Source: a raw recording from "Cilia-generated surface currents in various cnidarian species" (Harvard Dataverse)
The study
The authors filmed live cnidarians of many groups (including corals, anemones, octocorals, hydrozoans and jellyfish) after applying a concentrated suspension of fluorescent beads, to trace any water movement along the body surface. There are usually three specimens or colonies per species; no treatments or controls are recorded.

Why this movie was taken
It is one recording of this survey, Fungia sp. specimen #2, a solitary stony coral (one polyp with radial ridges and a slit mouth). Beads are 63-75 µm, seen as bright dots, clumps or clouds, and as discs when out of focus; application time is not recorded. It is a magnified colour-camera video under red fluorescence lighting; no tissue stain is recorded and cilia are not labelled. Orientation is unknown, and the animal may extend beyond the view. The round black border is the edge of the optics. Scale is about 26 µm/pixel (inferred). The excerpt has 300 frames, 0.1668 s apart, from 13.0 to 62.9 s of a 199 s video (one frame in 5 kept, margins cropped), overlapping the part the authors tracked. Beads can also move by sinking, leftover flow or the animal's own movement, and can stick in mucus; whole-view shifts and focus or brightness changes can come from the camera or operator.

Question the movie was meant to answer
Do beads move along the surface of this coral, and if so where, in which direction and how fast?

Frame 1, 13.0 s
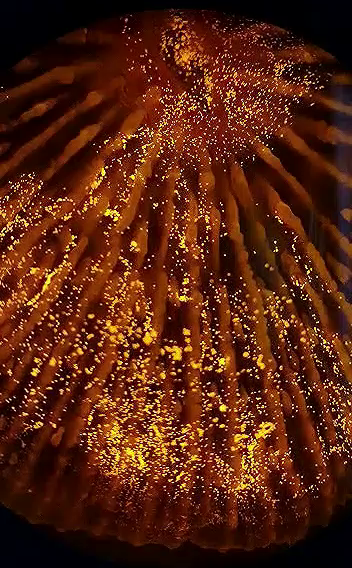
This *Fungia* is a single large polyp: a thin living sheet drapes its skeleton, raised into ridges over the radial septa that converge on a slit-like mouth. In corals generally, the surface epithelium carries beating cilia and mucus-secreting cells. Cilia drag the adjacent water and mucus along, shedding sediment, carrying food and renewing the layer through which gases exchange. In mushroom corals, ciliary cleaning has been described as running mainly from mouth to margin, with reversal during feeding in some corals. The beads test whether this individual drives such a flow, and along which paths.

The polyp is already loaded with beads. They lie in and around the mouth, with many single beads over the smooth oral disc; farther out, many sit along the septa and in the grooves between them. Larger aggregates occupy the mid-disc, probably beads bound in mucus, although some rounded blobs may be beads suspended above the focal plane. A dense band lies just inside the margin, while the outermost rim is nearly bare.

That band could mean outward transport has begun, but uneven application or settling could produce it too. Likewise, beads in the mouth do not establish ingestion. Direction and speed must come from tracking beads against the fixed septa.

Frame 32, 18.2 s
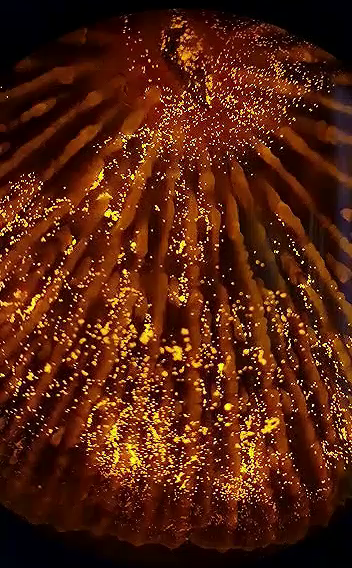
The coral is sending most of its loose beads from mouth to margin along the grooves between septa. On both flanks and in the middle sector, about 180 small beads run outward faster than 0.12 mm/s during these 5.2 s and none runs mouthward. The typical speed is 0.16 mm/s and the fastest about 0.3 mm/s at the inferred scale, while the septa stay within 0.01 mm. Beads in one groove follow each other at similar speed. Cilia lining the grooves are the likely driver: near-surface ciliary flow averages 0.27-0.34 mm/s in black corals [PMC13319206]. Beads rolling down a slope would look similar.

Transport is uneven. The largest mid-disc clumps and a pair of flank aggregates creep at only 0.02-0.04 mm/s, so they are held or lie outside the stream, and beads on the smooth oral disc hardly move. One dense marginal patch stays in place, while beads spill outward past another toward the rim.

Bead cover in the mouth thins. Those beads could have sunk into the pharynx or been pushed aside; swallowing is not shown.

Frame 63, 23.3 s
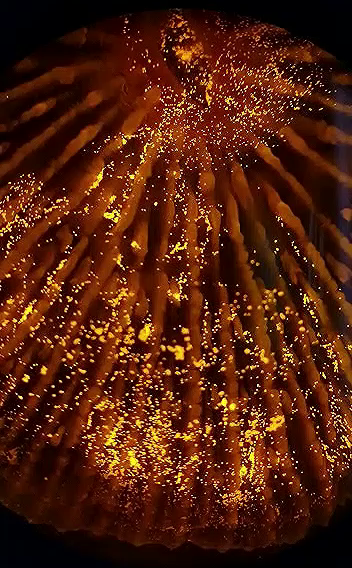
The coral keeps its groove traffic running and now carries a larger load in it. A compact aggregate travels toward the margin alongside a septum, advancing about 0.9 mm in 5.1 s (roughly 0.18 mm/s at the inferred scale) and closing on a rounded clump that barely moves. It is no exception: about 190 small beads run outward over the polyp at a typical 0.17 mm/s, and only two run the other way. A bead cluster and single beads moving at about the same rate fits both riding one stream at the surface, as groove cilia would drive; steady sliding down a slope remains possible, but whole-view drift does not.

The largest mid-disc clumps are again almost fixed, anchored in mucus or above the stream. The middle of the disc is clearing, with about a fifth fewer bright single beads than at 13.0 s, although some may have settled out of sight in the grooves.

Bead cover over the mouth thins slightly further, without showing where those beads went. Near one marginal patch beads keep passing onto the rim.

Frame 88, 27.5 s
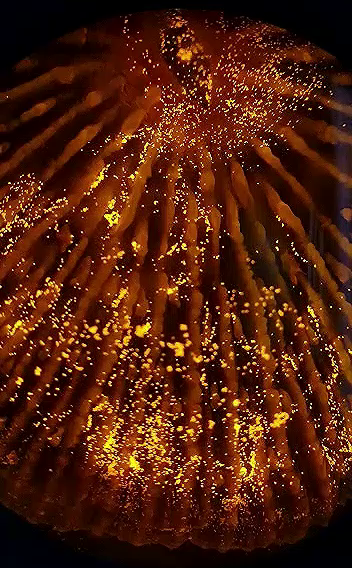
The coral's groove path carries one load past another that stays behind. The compact aggregate that was closing on a near-stationary clump now slips beside it and goes on to the upper edge of a dense marginal patch. It covers about 0.7 mm in 4.2 s, the same 0.18 mm/s as before at the inferred scale, while the clump it passes shifts only about 0.1 mm, mouthward and sideways. The two neither merge nor drag each other, so they probably sit in different layers: the mover in a ciliary stream at the surface, the other in anchored mucus or suspended higher. Steady speed fits continuous ciliary drive, but sliding downslope is not excluded.

Small beads go on running outward in many grooves, about 125 of them at a typical 0.16 mm/s with none returning, so the stream is as fast as before but carries fewer beads. The largest mid-disc clumps make no outward progress. At one stretch of the margin beads still cross onto the rim. Beads in the mouth rearrange without showing swallowing.

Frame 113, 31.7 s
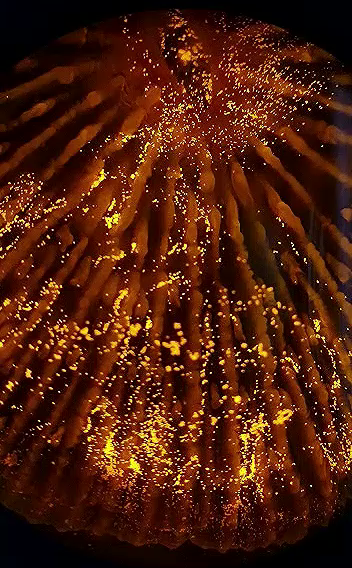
The coral's load now looks split between beads running at the surface and blobs drifting above it. Several large, soft-edged mid-disc aggregates shift sideways together across the septa by about 0.13 mm in 4.2 s (roughly 0.03 mm/s at the inferred scale). The septa stay in place, so this is not camera drift. One blob pulls away from a sharper aggregate beside it that had appeared joined to it; the pair was probably only overlapping in the view. Cilia in the grooves would be expected to drive radial movement, so this shared sideways motion fits suspended clumps, or a loose mucus sheet, carried by slow flow above the ridges. The paired flank aggregates, at 0.06 mm/s outward and sideways, may share it.

Below, about 100 small beads still run outward along grooves at a typical 0.16 mm/s, and only one runs back. The compact aggregate slows to about 0.08 mm/s and merges with the marginal patch, so delivery there is followed by retention, probably in mucus.

The mouth keeps its central bead clump, with no evident swallowing.

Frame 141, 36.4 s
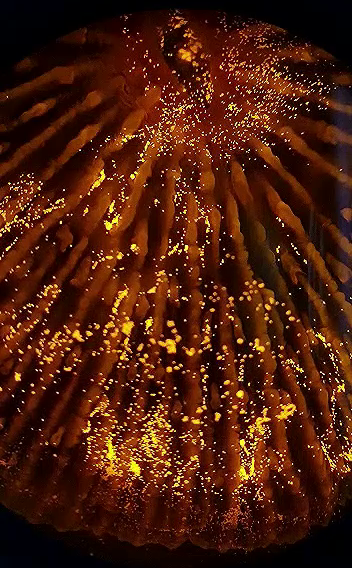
The coral now shows opposed movement at the surface and above it. Several rounded clumps in the outer mid-disc drift mouthward by about 0.1 mm in 4.7 s (roughly 0.02 mm/s at the inferred scale), while nearer the center the large aggregates go on creeping sideways. Septa and margin stay in place, so this is not camera drift. Because these directions diverge, a single rigid mucus sheet, one option I raised earlier, looks less likely than a weak, uneven flow over the ridges. That flow could be leftover swirl, or water drawn in to replace what cilia push outward; the frames cannot separate these.

At the tissue, small sharp beads in one mid-disc groove regroup from a loose arc into a radial file extending toward the margin. Across the polyp about 105 small beads run outward at a typical 0.17 mm/s against one inward, several times faster than the drift above. A flank aggregate moves outward and sideways at only about 0.06 mm/s, closer to that slow upper drift.

One dense marginal patch stays put, while loose beads beside another creep outward. The bead clump in the mouth rearranges, and cover around it is thinner, without evident swallowing.

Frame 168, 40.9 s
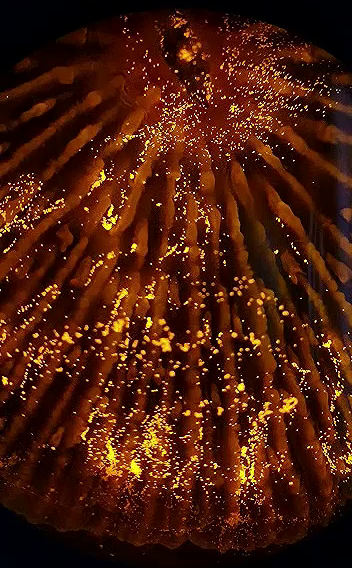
The water above the coral keeps drifting across the disc and toward the mouth, while groove traffic runs beneath it the other way. The mouthward drift now includes a large aggregate just inside the marginal band: it and a rounded clump nearby move inward by about 0.15-0.2 mm in 4.5 s (roughly 0.04 mm/s at the inferred scale). Closer to the mouth, large clumps and a group of ring-like discs slide mainly sideways by a similar distance. The rings are probably out-of-focus beads, which supports suspension over mucus attachment for that group.

The radial file of small beads heads outward at about 0.15 mm/s, reaches the rounded clump coming the other way and starts to pass beneath it, direct evidence of two layers. Elsewhere small beads run outward at a typical 0.17 mm/s, the fastest near 0.3. Beyond one stretch of margin, a few faint beads drift inward over the rim at about 0.07 mm/s, as a return flow feeding ciliary transport would produce, though leftover swirl could too.

The dense marginal cores stay in place. The bead clump in the mouth persists, without evidence that drifting beads are being captured.

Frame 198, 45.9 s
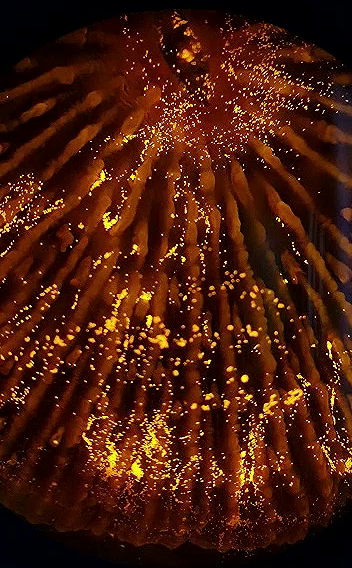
The suspended load now traces one slow curved path above the polyp, which probably accounts for much of the slow drift reported earlier. Just inside the marginal band, clumps slide mouthward and across the septa by about 0.2 mm in 5 s (roughly 0.04 mm/s at the inferred scale). Nearer the mouth, clumps and ring-like beads also go mouthward but slant the opposite way, and the large central aggregates creep sideways. On the adjacent flank, clumps keep moving away from the middle sector, and the isolated flank aggregate leaves the view. Turning across the septa could be part of an eddy, either leftover swirl or one fed by ciliary currents; the slow flank drift now looks like part of it.

The groove stream is separate. About 80 small beads run outward at a typical 0.17 mm/s, the fastest near 0.3, and none returns. Beads of the radial file emerge on the marginal side of the rounded clump, which keeps its size and goes on mouthward.

On the tissue, the dense marginal cores stay in place. Some of their beads look more strand-like, as mucus binding could produce. The mouth's bead clump persists without evident swallowing.

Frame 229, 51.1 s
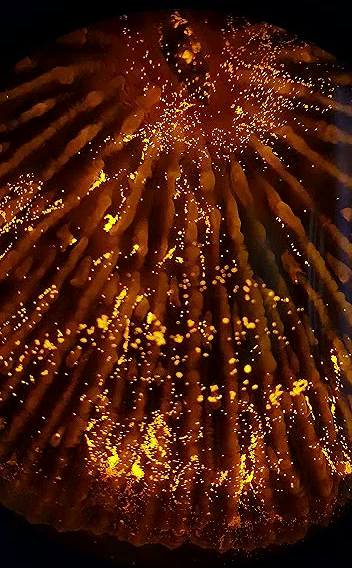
The coral is moving beads outward along its grooves while the water above carries other beads the opposite way. On the flank where the upper flow turns mouthward, a loose group of small, sharp beads starts on the mouth side of a large clump, slips past it and strings out into a radial file on its marginal side. These beads travel roughly 0.7-0.9 mm in 5.2 s (about 0.15 mm/s at the inferred scale), while the clump goes mouthward and sideways by about 0.25 mm. A neighbouring streak nearer the edge also moves outward, by about 0.3 mm.

One eddy cannot easily explain this two-way traffic. Ciliary drive within the groove is the likely cause, with stretching in mucus perhaps making the file; beads sliding downslope remain possible. About 60 other small beads run outward at a typical 0.18 mm/s and none runs mouthward, so the stream has not slowed although it carries well under half the beads it did at first.

Ring-like beads nearer the mouth keep drifting sideways and mouthward at about 0.04 mm/s. The dense marginal patches and the mouth's bead clump stay in place.

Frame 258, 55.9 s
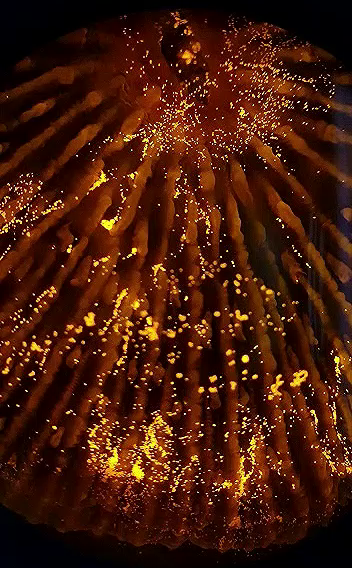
The coral's flow stays layered: loads at or near the tissue move outward while the suspended load continues around its curved path. On the flank where the file formed, the small, sharp beads advance along the groove toward the margin by only 0.2-0.3 mm in 4.8 s (roughly 0.05-0.07 mm/s at the inferred scale), while the large clumps beside them slide mouthward by about 0.25 mm. The file has slowed to less than half its earlier speed, but single beads in other grooves still run at a typical 0.17 mm/s, up to nearly 0.3. The slowing is therefore local, as mucus drag on a bound string, weaker local ciliary drive or a gentler slope could produce.

In the inner mid-disc, a streak of bound beads travels outward and sideways at about 0.12 mm/s. A small clump beside it closes in and joins it, giving a forked shape, probably because their mucus sticks together. Ring-like beads nearby drift sideways and mouthward, so the upper flow probably does not carry it.

The dense marginal patches and several clumps between inner septa hold position, consistent with retention. The mouth's bead clump persists without evident swallowing.

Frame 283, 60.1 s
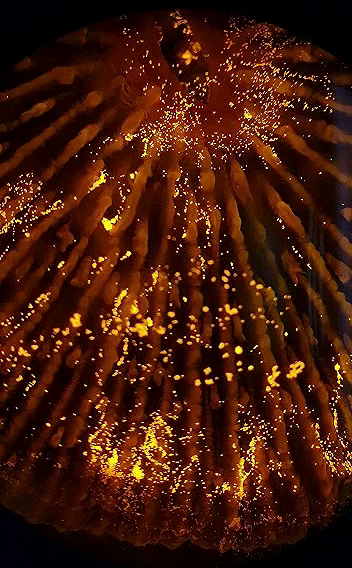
The suspended load now follows one arc over the polyp. Clumps just inside the marginal band move mostly mouthward by 0.2-0.25 mm in 4.2 s (about 0.06 mm/s at the inferred scale). Nearer the centre, large aggregates and ring-like beads slide across the septa by 0.25-0.3 mm. On the far flank, a compact aggregate heads outward along its groove at about 0.11 mm/s. I no longer see the opposed sideways limbs described earlier, so a curved stream is established better than a closed eddy. The stream is also two to three times faster than when I first noted it, so something is probably feeding it: ciliary currents, or flow from outside.

At the tissue, few loose beads remain, but those few still run outward at a typical 0.19 mm/s, up to 0.3, and none runs mouthward. A radial bead string stays beside its septum while a large clump drifts toward it, consistent with mucus holding the string. The forked strand still creeps outward, but at only about 0.05 mm/s, and becomes more compact, perhaps as its mucus recoils or meets resistance.

The marginal patches and the mouth's bead clump stay put, without evident swallowing.

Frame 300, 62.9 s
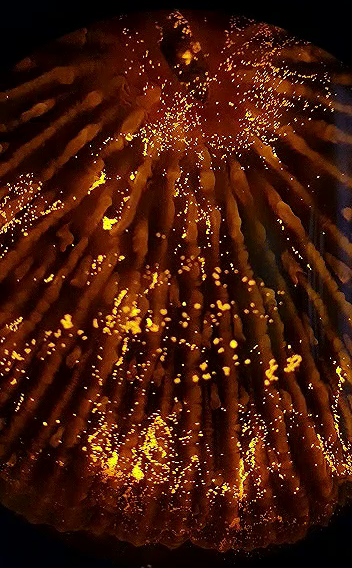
The coral still sheds beads outward along its grooves faster than the suspended load drifts above them, though few loose beads are left to carry. On one flank a compact aggregate advances toward the margin in step after step, covering about 0.5 mm in 2.8 s (roughly 0.17 mm/s at the inferred scale). A loose string of beads ahead of it, which had crept at under 0.1 mm/s, now runs at about 0.3 mm/s, as if freed from a hold. Both follow the neighbouring septa, as ciliary drive in a groove would produce, although sliding downslope remains possible. Single beads elsewhere keep their typical 0.18 mm/s.

The curved stream persists: outer clumps move mouthward and inner mid-disc aggregates slide across the septa at about 0.06-0.09 mm/s, slightly faster than before and roughly three times the speed near 30 s. Leftover swirl should fade, so this weakens my earlier preference for it and makes a sustained ciliary or external drive more plausible.

Bead strings beside the septa, the inner-septal clumps and the marginal patches stay put, consistent with mucus retention. The mouth keeps its clump, without evident swallowing.

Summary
The polyp's septa form radial grooves in which ciliated epithelium and mucus probably move particles, as described in other corals. Cilia and mucus are not labelled here. At 13.0 s beads lie over the mouth, disc and grooves, with a dense band inside a nearly bare margin. From the start, hundreds of single beads run outward along the grooves at a typical 0.16-0.19 mm/s, and almost none runs back. The speed holds to 62.9 s while the traffic thins to about a quarter, because loose beads run out: bright beads in the middle disc fall by about 60%. A compact aggregate rides this stream at 0.18 mm/s, passes a nearly stationary clump by 27.5 s and joins a marginal patch by 31.7 s. Rounded clumps and ring-like beads, probably suspended, cross the septa or drift mouthward, first at about 0.02-0.03 mm/s and by the end at 0.06-0.09 mm/s along one curved stream. Marginal cores stay put but become more strand-like. The polyp therefore seems to combine outward groove transport, local mucus retention and slow overlying flow. The mouth keeps a bead clump, with no swallowing seen.

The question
The movie answers partly. Beads do move along the surface, outward in the grooves on both flanks and in the middle sector, mostly at 0.12-0.25 mm/s and at most about 0.35 mm/s (inferred scale). Two other specimens filmed the same way show the same outward bias, typically at about 0.14 and 0.07 mm/s. Steady movement beside fixed septa rules out camera drift. Ciliary drive is inferred: the speeds resemble near-surface ciliary flow in black corals, averaging 0.27-0.34 mm/s [PMC13319206], but sliding downslope could look similar. A second population moves mouthward and across septa, clearest from 36 to 62.9 s. It probably lies above the tissue, so its speed should not be read as surface flow. Many beads on the oral disc, inner septa and margin barely move, so no single speed describes the polyp.

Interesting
First, outward groove traffic runs beneath mouthward drift; between about 37 and 46 s a file of beads passes under a clump going the other way, and a few faint beads drift inward over part of the rim. This could be a ciliary recirculation that returns water, and perhaps food, toward the mouth. I am confident of the two directions, but not of the cause: the overlying stream roughly triples in speed, which argues against simply fading swirl, yet external flow remains possible. Side-view particle tracking in still water, with and without reversible ciliary inhibition and beside a dead skeleton, would test it.

Second, scattered beads near the margin and between inner septa condense into strands or compact clumps that hold position. This could be mucus gathering particles before shedding them. I am moderately confident of the consolidation, less of mucus. Lectin staining, a mucolytic and longer filming could show binding and release.

Third, the mouth loses more than half of its bead cover, gradually over the whole excerpt, but retains a central clump. The lips might sort or reject particles, or beads might sink into the pharynx. Confidence is low. Close-up filming with food-coated and plain beads, followed by gut counts, would distinguish these.

